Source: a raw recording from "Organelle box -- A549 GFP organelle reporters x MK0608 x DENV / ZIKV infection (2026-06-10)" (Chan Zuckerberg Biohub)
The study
Live human lung adenocarcinoma A549 cells carry one GFP organelle marker and one mCherry virus reporter. Wells combine dengue virus, Zika virus or no infection with MK-0608, an inhibitor of viral genome replication, or its solvent DMSO.

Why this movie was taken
It is one field of well C2 (dengue virus, DMSO vehicle), one of 16 filmed there with this marker; the collection allows comparison with uninfected and MK-0608 wells. Fields of a well may overlap and are not independent replicates. Top left: GFP-TOMM20, mitochondrial outer membrane. Top right: label-free phase, one plane. Bottom left: mCherry pAL40, a dengue infection sensor; from general knowledge, not the record, such sensors are anchored in the endoplasmic reticulum and move to the nucleus when cut by the viral protease. Bottom right: merge, GFP green, mCherry magenta. Spinning-disk confocal, 0.352 µm per pixel. Four frames, at 0, 6, 12 and 18 h after filming began, a few hours after virus addition; dose not given. GFP is a maximum projection that may miss part of the cell depth. Fluorescence is reduced in size, gamma 0.7, fixed contrast; bright parts can saturate. No bleaching, drift or focus correction. Cells can move, divide or detach unseen between frames.

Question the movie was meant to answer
Over 18 h in dengue-exposed, vehicle-treated cells, do the sensor's location and brightness, the mitochondria or the cells' shape and number change, and if so when and in which cells?

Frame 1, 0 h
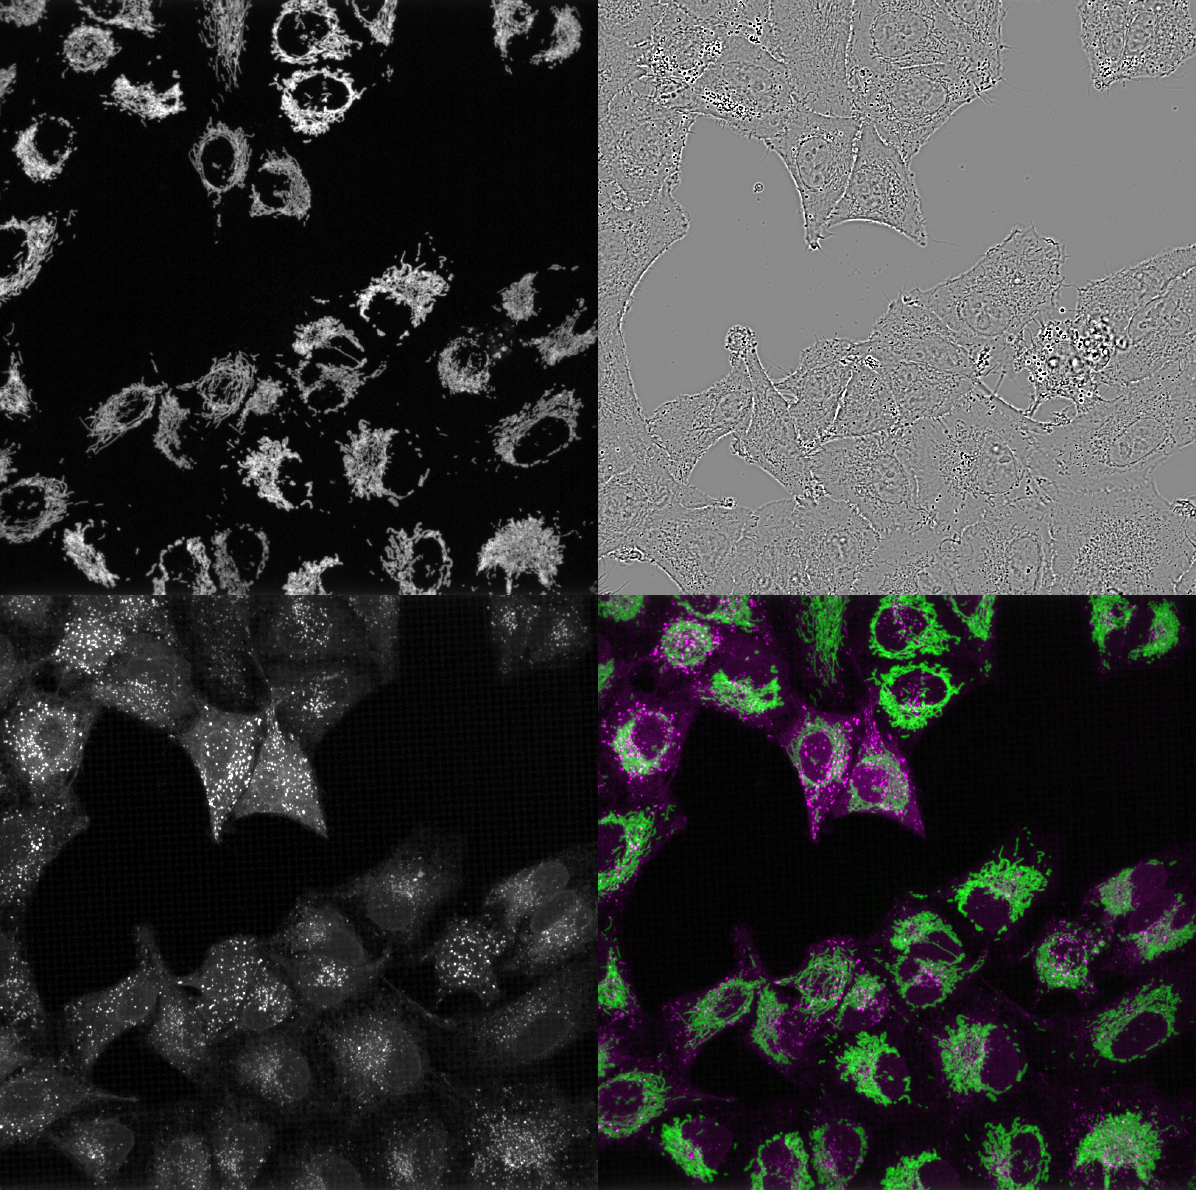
These A549 lung epithelial cells have met dengue virus within the last few hours. Dengue's RNA is translated at the endoplasmic reticulum into a polyprotein, which the viral NS2B-3 protease cuts. The virus then copies its genome on remodelled ER membrane. If pAL40 works like a published ER-anchored dengue sensor, that protease frees mCherry from the ER to enter the nucleus [PMC9640912]. GFP-TOMM20 reports the mitochondrial network, whose shape follows fusion, fission and cell stress. DMSO leaves replication unblocked, so the test is whether nuclear mCherry rises, and in which cells mitochondria or survival then change.

At the start most cells look healthy: they lie flat and attached in sheets around open gaps, with mitochondria gathered around or to one side of the nucleus. The networks already differ, long threads in some cells and short, thick pieces in others, before any sign of infection. The sensor forms bright puncta over a dim haze that outlines several nuclear envelopes, as ER anchoring predicts; the puncta are perhaps mCherry collected in lysosomes or aggregates. Sensor level varies widely, highest in two neighbours at the gap edge and in a granular, puncta-packed cell of the upper-left sheet. Several nuclei already carry a faint, smooth signal. Uninfected cells show the same, so it is baseline and only a rise above it would suggest cleavage. No nucleus clearly dominates its cell, giving no firm sign of infection yet. An area in the lower sheet is also crowded with refractile granules and vesicles, probably a stressed cell or debris on it, which a single frame cannot attribute to virus.

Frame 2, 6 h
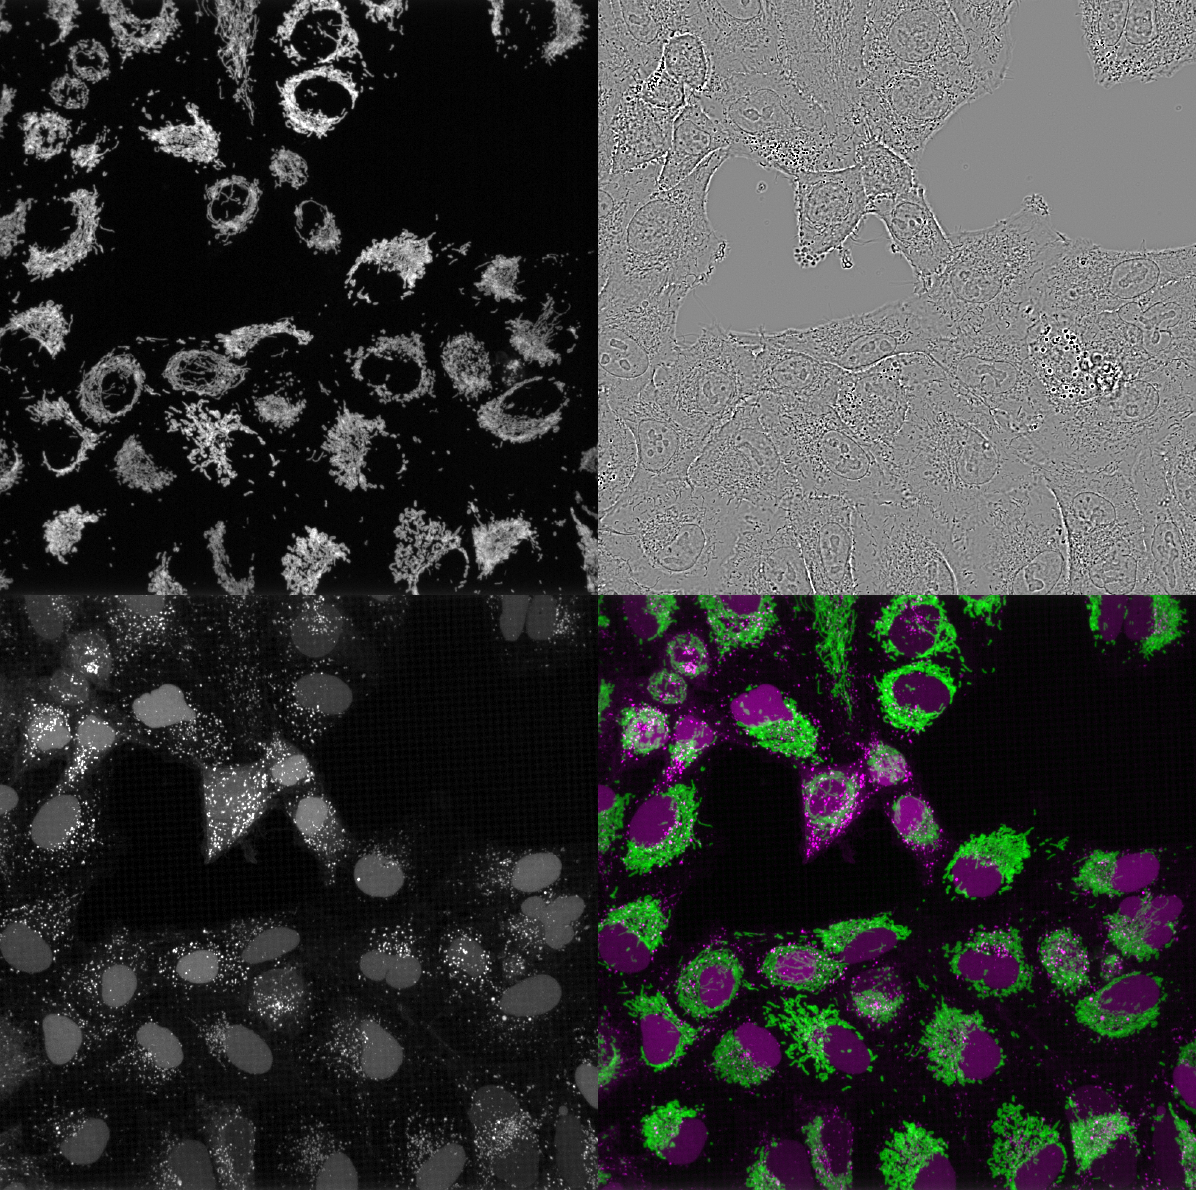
Dengue protease has probably become active in most of these cells. Nuclei that were faint now stand out as smooth mCherry ovals, while the cytoplasmic haze has faded, as expected if NS2B-3 cuts the sensor from the ER and nuclear import collects it. The one uninfected field compared for each treatment shows no such shift at this time, and an MK-0608-treated dengue field has only a few switched cells. The switch therefore depends on virus, and blocking genome replication delays it. In U2OS cells a similar sensor began moving about 8 h after infection [PMC9640912], so a widespread switch here suggests efficient, fairly synchronous infection. Puncta persist, as in uninfected cells, so that pool seems not to be released.

The bright triangular cell at the gap edge is the clearest exception: its sensor still fills the cytoplasm. A few dimmer cells also keep haze, including one granular cell in the lower sheet and two small adjoining cells at the upper left, probably newly divided. Beside the triangular cell, two smaller cells with bright nuclei stand where one bright neighbour was, probably its daughters.

Infection has not visibly caused cell loss. The sheets have spread and joined across part of the gap, and the granular patch persists without spreading. Mitochondria remain mixed, short and thick in some lower-sheet cells and long threads in others with nuclear mCherry, much as before the switch, so there is no sign that sensor cleavage goes with fragmentation. A few nuclei are lobed or paired.

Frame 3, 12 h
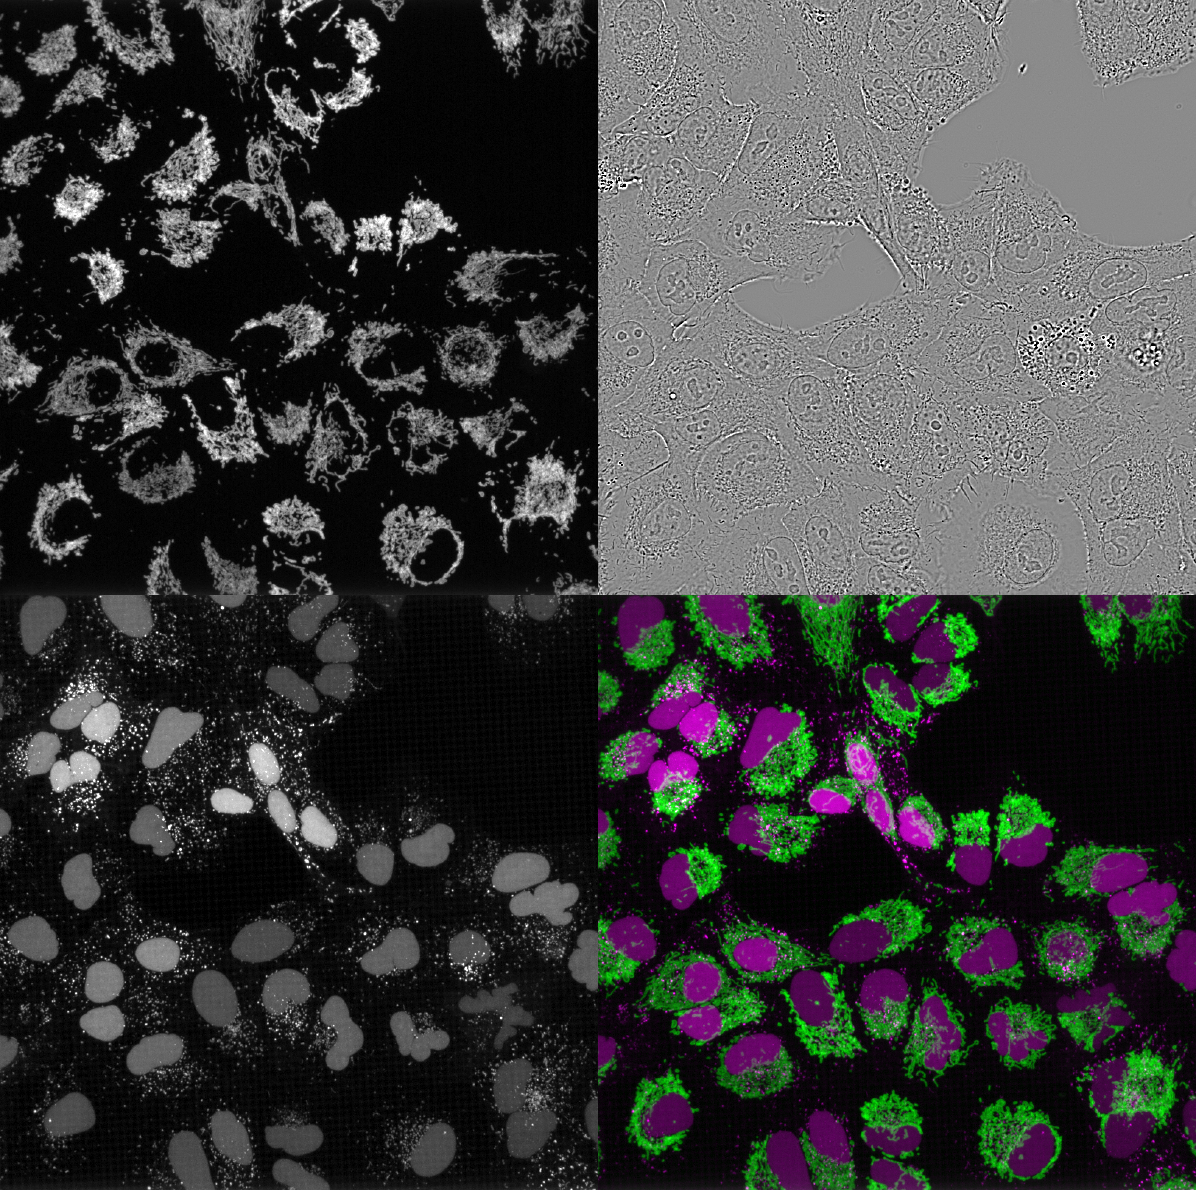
Cleaved sensor is still accumulating: nuclei that had already switched have mostly brightened further, by about a tenth to a half in cells that can be followed, with median nuclear signal about 1.5 times its 6 h level. Continuing NS2B-3 cleavage plus new sensor synthesis would explain this. The late cells have also converted. Where the bright triangular cell and its two neighbours stood, four compact cells carry strongly mCherry-filled nuclei and little haze; the triangular cell probably converted late and may have divided. One dim, many-lobed nucleus in the lower sheet still has a trace of haze and is probably a recent convert. The brightest nuclei are here and in the upper-left cluster, where sensor was already abundant. Nuclear brightness therefore probably reflects sensor supply as well as protease activity.

More nuclei are indented or lobed, roughly ten against three at 6 h by eye. In one upper-sheet nucleus the lobing deepened with no sign of division, and in several the hollow faces a cluster of puncta and mitochondria. Flavivirus replication membranes are known to gather beside the nucleus [PMC10754076] and could press there, but abnormal mitosis remains possible, and lobed nuclei also occur in cells whose sensor has not switched.

Mitochondria are short and thick in some cells and threadlike in others, including bright-nucleus cells, so no uniform collapse accompanies the switch. Cells still proliferate: single cells appear replaced by pairs beside the gap, and the two ring-mitochondria cells of the upper sheet by about four smaller ones. The gap keeps closing. The granular patch now resolves into vesicles ringing a cell with an intact nucleus and mitochondrial network, plus a separate clump beside it, so that cell is not dead.

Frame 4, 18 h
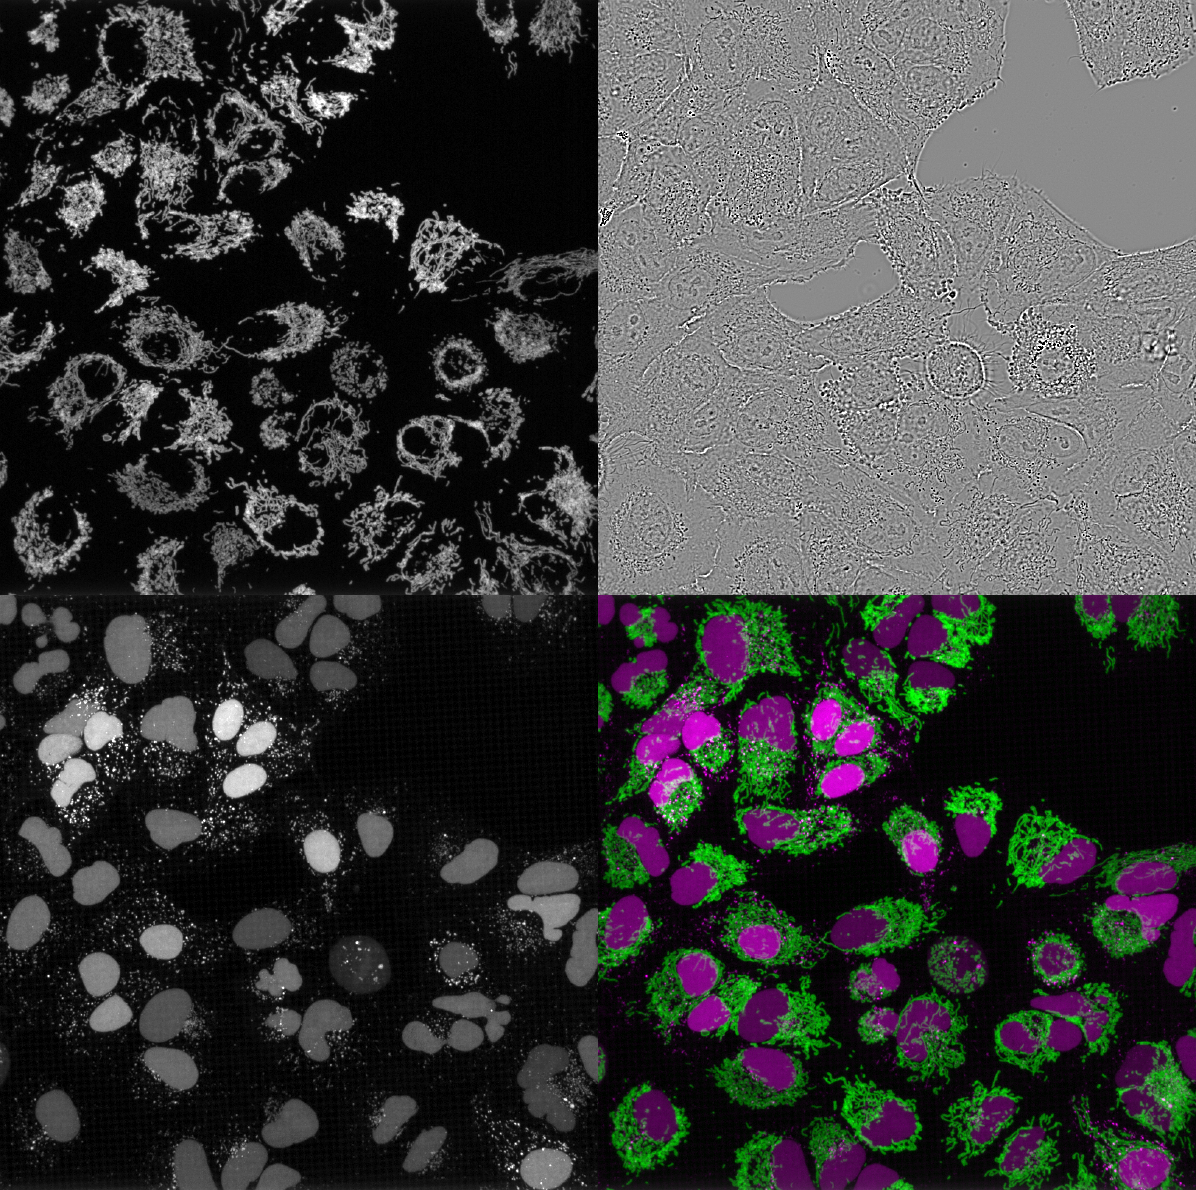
Infected or not, these cells are still cycling. In the lower sheet one cell has rounded up, tethered by fine retraction fibres, with its mitochondria broken into scattered pieces and its mCherry spread through the whole cell. This is most likely mitosis: nuclear envelope breakdown would let nuclear mCherry escape, so the signal there is dilution, not sensor reverting. It also suggests the nuclear pool is soluble rather than ER-bound, as cleavage predicts, while the puncta stay separate. A second cell cut by the field edge shows a similar rounded border with fibres and is probably dividing too.

Beside the rounded cell, two small cells with lobed nuclei stand about where one cell was, probably recent daughters. Other nuclei stay split into lobes or small fragments. Faulty division, pressure from replication membranes and this line's own tendency all remain possible: bi- and multinucleate cells and some lobed nuclei also occur in uninfected fields, so the shapes alone do not identify the cause.

Elsewhere nuclear mCherry has largely plateaued, the median rising only about 6 percent since 12 h, although the dim, many-lobed late nucleus has probably nearly doubled. The four bright cells keep their signal, three having moved away from the small gap, which narrows further. Many cells have long mitochondrial threads, so the mixture of forms persists without collapse. The vesicle-ringed cell survives, and no clear virus-induced death is visible by 18 h.

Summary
Dengue makes its proteins at the endoplasmic reticulum, where NS2B-3 protease cuts the viral polyprotein. The pAL40 sensor probably reports that cut by releasing mCherry to the nucleus, as a similar ER-anchored sensor does [PMC9640912]. At 0 h the A549 cells were spread in sheets, with sensor in cytoplasmic haze and puncta and only faint signal in some nuclei. By 6 h most cells had nuclear mCherry and less haze. A bright triangular cell at the gap edge and a few dimmer cells still held cytoplasmic sensor. By 12 h four cells with bright nuclei occupied the triangular cell's neighbourhood, and nuclei in general had brightened further. At 18 h nuclear signal had largely plateaued, while a rounded cell, most likely in mitosis, had mCherry throughout. Puncta persisted in many cells.

Mitochondria varied between short, thick forms and long threads from the first frame on, without general change. Cells kept spreading and apparently dividing, narrowing the gap between sheets. Several nuclei became lobed or fragmented, but no clear death appeared. Infected cells therefore seem to tolerate probable protease activity through 18 h.

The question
The movie, with its controls, answers much of it. Sensor location clearly changes: most cells shift between 0 and 6 h, and the triangular cell or its progeny between 6 and 12 h. Median nuclear signal rises about 1.5-fold from 6 to 12 h and only about 6 percent more by 18 h, and is highest where sensor was initially abundant. The shift needs dengue: the two uninfected fields compared, one with DMSO and one with MK-0608, keep cytoplasmic sensor for 18 h, while a second field of this well repeats the shift. MK-0608 delays but does not abolish it in the one treated dengue field examined, where few nuclei fill by 6 h but most by 18 h; incoming genomes may still be translated, or the block may be incomplete. Mitochondrial width and length across the field stay nearly constant and within the range of the other fields. Cells crowd and visible nuclei increase, through division and perhaps migration; six-hour gaps prevent reliable lineages. Open gap falls from about 22 to 9 percent of the field. Nuclear lobing is conspicuous at 12 and 18 h, but its link to dengue is unproven. One well per condition was compared, so independent wells are still needed.

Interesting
First, lobed and fragmented nuclei accompany continued proliferation. Division errors, perinuclear viral membranes and this line's baseline all remain candidates: one nucleus grew more lobed without visibly dividing, some hollows face puncta and mitochondria, yet lobed nuclei also occur in uninfected cells and in cells whose sensor has not switched. Confidence is high in the shapes, low in the cause. Filming a DNA label every few minutes, with and without virus, would test it.

Second, the triangular cell kept cytoplasmic sensor at 6 h while its smaller neighbours, probably newly divided, had bright nuclei. Later infection, slower cleavage or excess sensor could explain this. Division might aid relocation, but two ring-mitochondria cells in the upper sheet gained nuclear signal by 6 h without visibly dividing. Confidence is moderate in the delay; frequent imaging, viral RNA staining and an uncleavable sensor would separate these.

Third, puncta outlast the haze and are equally present in uninfected cells, suggesting a virus-independent pool that protease cannot release, perhaps mCherry in lysosomes, where it stays fluorescent [PMC3931630]. Confidence is high in persistence, low in identity. Lysosome labelling and blots for cleaved sensor would test this.

